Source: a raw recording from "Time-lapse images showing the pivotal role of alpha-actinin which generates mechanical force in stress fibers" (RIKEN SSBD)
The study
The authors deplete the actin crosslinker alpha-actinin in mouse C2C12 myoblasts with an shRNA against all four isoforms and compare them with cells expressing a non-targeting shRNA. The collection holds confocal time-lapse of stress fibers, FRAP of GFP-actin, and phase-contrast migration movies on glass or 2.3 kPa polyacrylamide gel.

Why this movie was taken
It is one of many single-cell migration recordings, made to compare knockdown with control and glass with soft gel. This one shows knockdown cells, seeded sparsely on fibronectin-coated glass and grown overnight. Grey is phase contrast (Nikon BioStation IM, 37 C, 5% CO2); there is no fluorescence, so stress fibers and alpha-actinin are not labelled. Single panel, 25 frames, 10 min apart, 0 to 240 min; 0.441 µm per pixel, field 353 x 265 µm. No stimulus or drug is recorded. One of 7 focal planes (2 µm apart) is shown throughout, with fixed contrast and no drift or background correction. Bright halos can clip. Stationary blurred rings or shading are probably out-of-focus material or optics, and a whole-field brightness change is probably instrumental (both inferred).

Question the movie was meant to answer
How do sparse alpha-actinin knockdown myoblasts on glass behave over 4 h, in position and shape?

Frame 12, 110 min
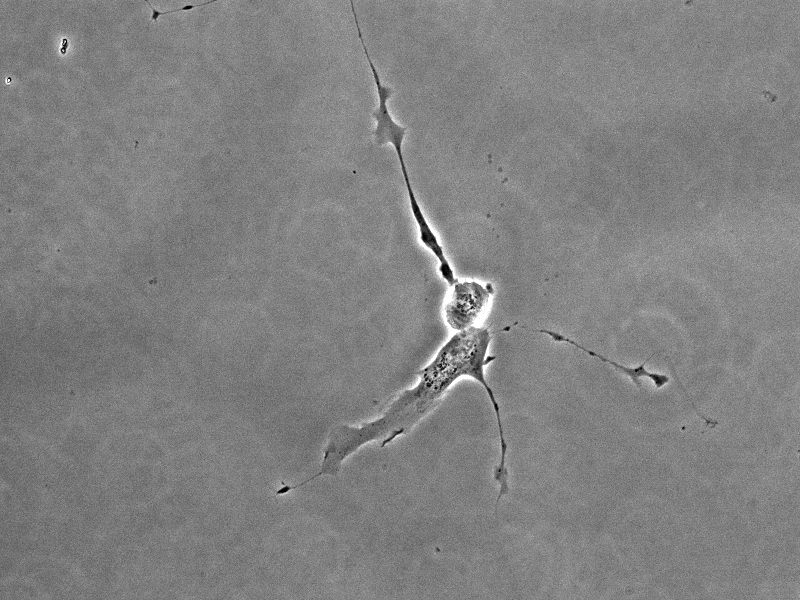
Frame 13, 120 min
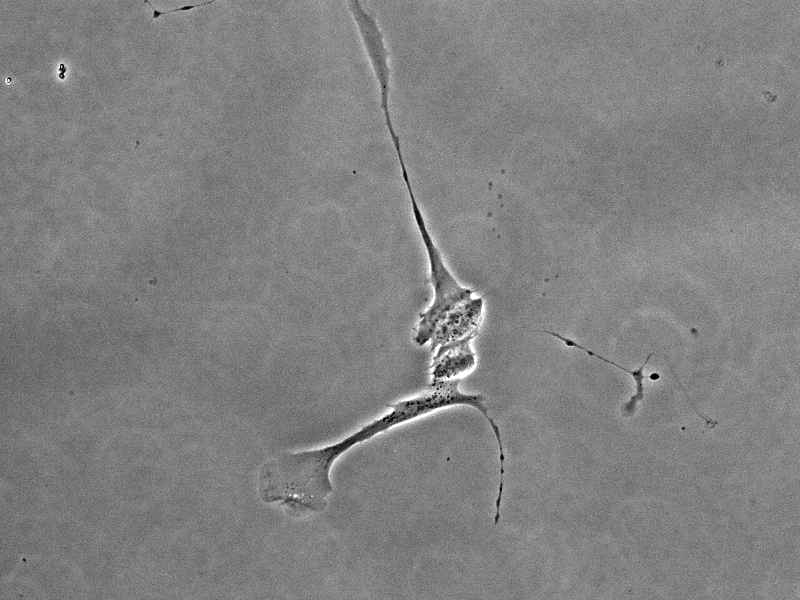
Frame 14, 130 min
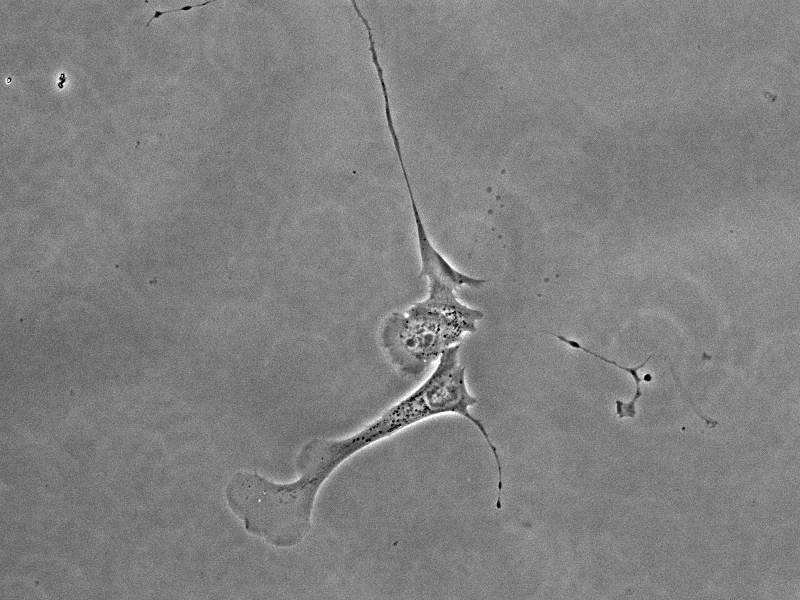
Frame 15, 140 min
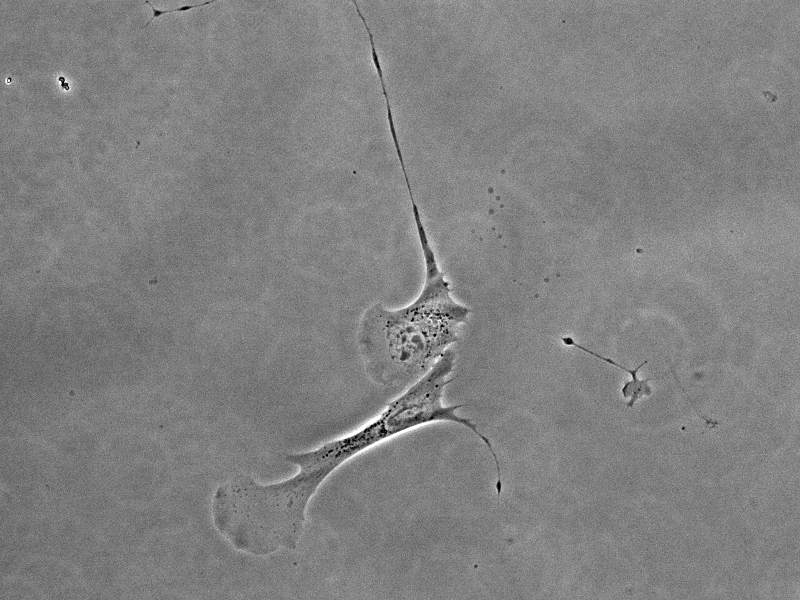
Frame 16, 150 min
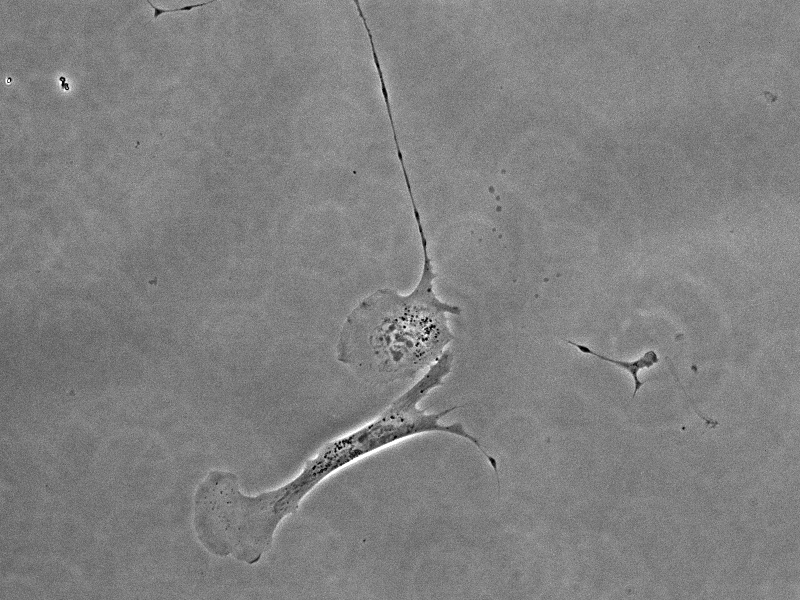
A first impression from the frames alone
The daughter travels along the mother's old arm path, and its nucleus stalls near where that arm's tip lay at 0 min. Seen: the lower daughter's body and nucleus run down the line of the mother's lower-left arm. From 200 to 240 min the nucleus sits roughly 10 µm from where the arm's dense tip lay at 0-10 min. The fan had already passed that place by about 130 min, and it splits around 190-200 min as the body leaves the old path. Known: migrating cells can modify the surface they cross and later prefer it. Inference: the mother's arm may have laid a footprint of remodelled fibronectin, residual membrane or adhesions, so the daughter inherits a route as well as a protrusion. Travel would be persistent on the track and indecisive beyond it. The retained tether alone, or chance, could also explain the match.

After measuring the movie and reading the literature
A daughter cell fills its inherited arm
In one dividing mouse muscle precursor cell, one daughter poured into a long arm that the mother had kept attached throughout division, and its nucleus came to rest near where that arm had ended; the kept arm can explain the route without a trail on the glass, although a trail was not tested.

The decisive tests of a surface trail, labelling residue and cutting the arm, cannot be run on these phase-contrast movies, and only two divisions were found in six movies. The trail is therefore unsupported, not disproved.

What is seen is one lower daughter travelling along the mother's lower-left arm. Drift is under 1 µm. From frame 14 its nucleus stays within 7 µm of the arm's line, moves 1.4-2.1 µm/min until 170 min, then slows below 0.7 and rests about 10 µm from the arm's 0-min tip.

At the time that matters, that route is still part of the cell. The mother keeps the arm as a continuous thread through metaphase and cytokinesis, and at 100-120 min the daughter's cytoplasm enters and thickens it. During filling, 65% of newly covered area lay on the mother's footprint; afterwards it was pooled 8%, or up to 26% with a generously widened footprint. The front had passed the tip by 120 min, and the nucleus was fastest when the front was 53 µm beyond it. Persistence on the track and indecision off it does not describe the front, although it does loosely describe the nucleus, which slows at the tip.

The control gives a small comparison. A daughter that kept the left arm moved 81 µm along its direction and stopped 10.7 µm from the old tip; its sister, with the right arm withdrawn, moved 33 µm, 40° off. Over both divisions, 2 of 3 daughters keeping a main arm travelled within 5° of it; the third first spread sideways and ended 39° off. One inherited arm was withdrawn instead of followed.

Several measurements go against the simple tether account. In the control, the arm had partly shortened before the nucleus crossed its ground, and the arm lay along the division axis. The sister without a thick arm put 41-87% of its early new area on the mother's old ground, which fine retraction fibres, proximity or a footprint could all produce. I therefore give the retained arm about 75%. The stall as a balance between front and anchored rear is inferred; its match to the tip may be chance.

Alpha-actinin loss is not required, as one control daughter behaves alike. A single chosen focal plane could hide thin fibres, and 10-min sampling could miss a brief break in the arm; with drift this small, neither these nor excerpting creates the path match. There is no projection or averaging.

The probable source paper could not be opened. Respreading along retained attachments into the mother's footprint is already in print (PMC7614879), as are retained mitotic protrusions (PMC7619237) and self-laid trails (PMC8257581). Low score.

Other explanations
1. Surface footprint (fibronectin, membrane, adhesions) guides the nucleus and stops it at the edge: about 8% as main cause. For: nucleus slows near an old tip in 2 of 2 arm-following daughters; control right daughter re-covered the mother's ground (41-87%, frames 5-11), although thin retraction fibres and simple proximity also give that and no chance level was computed. Against: the main lower front passed the supposed edge without turning back, with about 74-92% of later pooled new area off the footprint; ground under the main movie's severed right arm was not entered. A partial contribution is not excluded.
2. Division axis plus early post-mitotic movement (PMC10553821): about 10% as main cause, and a likely contributor. In the control the kept arm lies nearly along the axis, so the two are confounded; in the main movie the lower daughter turns from a near-vertical axis toward the arm.
3. Other causes, including ordinary persistent migration: about 7%.
4. Chance for the exact stopping place: more likely than not, untested; the tip wandered and only about 40 min of stall is recorded.
5. Artefact: <1%. Alpha-actinin loss as a necessary cause: unlikely, since 1 control daughter does the same.

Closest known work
Nearest: PMC7614879 (opened, passages): says retraction fibres keep a memory of interphase shape and daughters respread along them into the mother's footprint. Same: reoccupying the mother's outline along retained attachments. Differs: MCF10A, many fine fibres rather than one long arm, no nuclear stall. What is left as new: only one nucleus stopping near an old arm tip, with a second similar case in a control, neither shown to be more than coincidence.
PMC7619237 (opened, passages): elongated endothelial and neural crest cells keep protrusions through mitosis ('isomorphic division'). Same: retained protrusions. Differs: cell types; no stall at an old tip in the passages read.
PMC8257581 (opened, passages): MDCK cells lay fibronectin and laminin footprints and reverse at their edges. Same: the proposed mechanism. Differs: the cell's own trail, not mother to daughter; here the front crossed the edge.
PMC10553821 (opened, passages): fast, persistent movement for 3 h after division in skin mesenchyme.
PMC10431708 (title and opening only): fibroblast membrane tracks guide cancer cells.

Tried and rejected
Rotated-footprint null: not a test of a trail, since the daughter starts attached to the arm. Phase-correlation drift test failed on a library argument, replaced by direct correlation. Column-minimum ridge tracing is unreliable near particles and halos; weak support only. Masks include halos, run a few µm outside the edge and can lose the thinnest arm, so footprint fractions are approximate; widening was tried. My earlier statement that old ground by itself does not matter was dropped: the control right daughter (41-87%) and the main upper daughter (7-55% of new area on the footprint, frames 14-25) do re-cover some of it. Persistence on and off footprints across many divisions could not be done with two divisions.

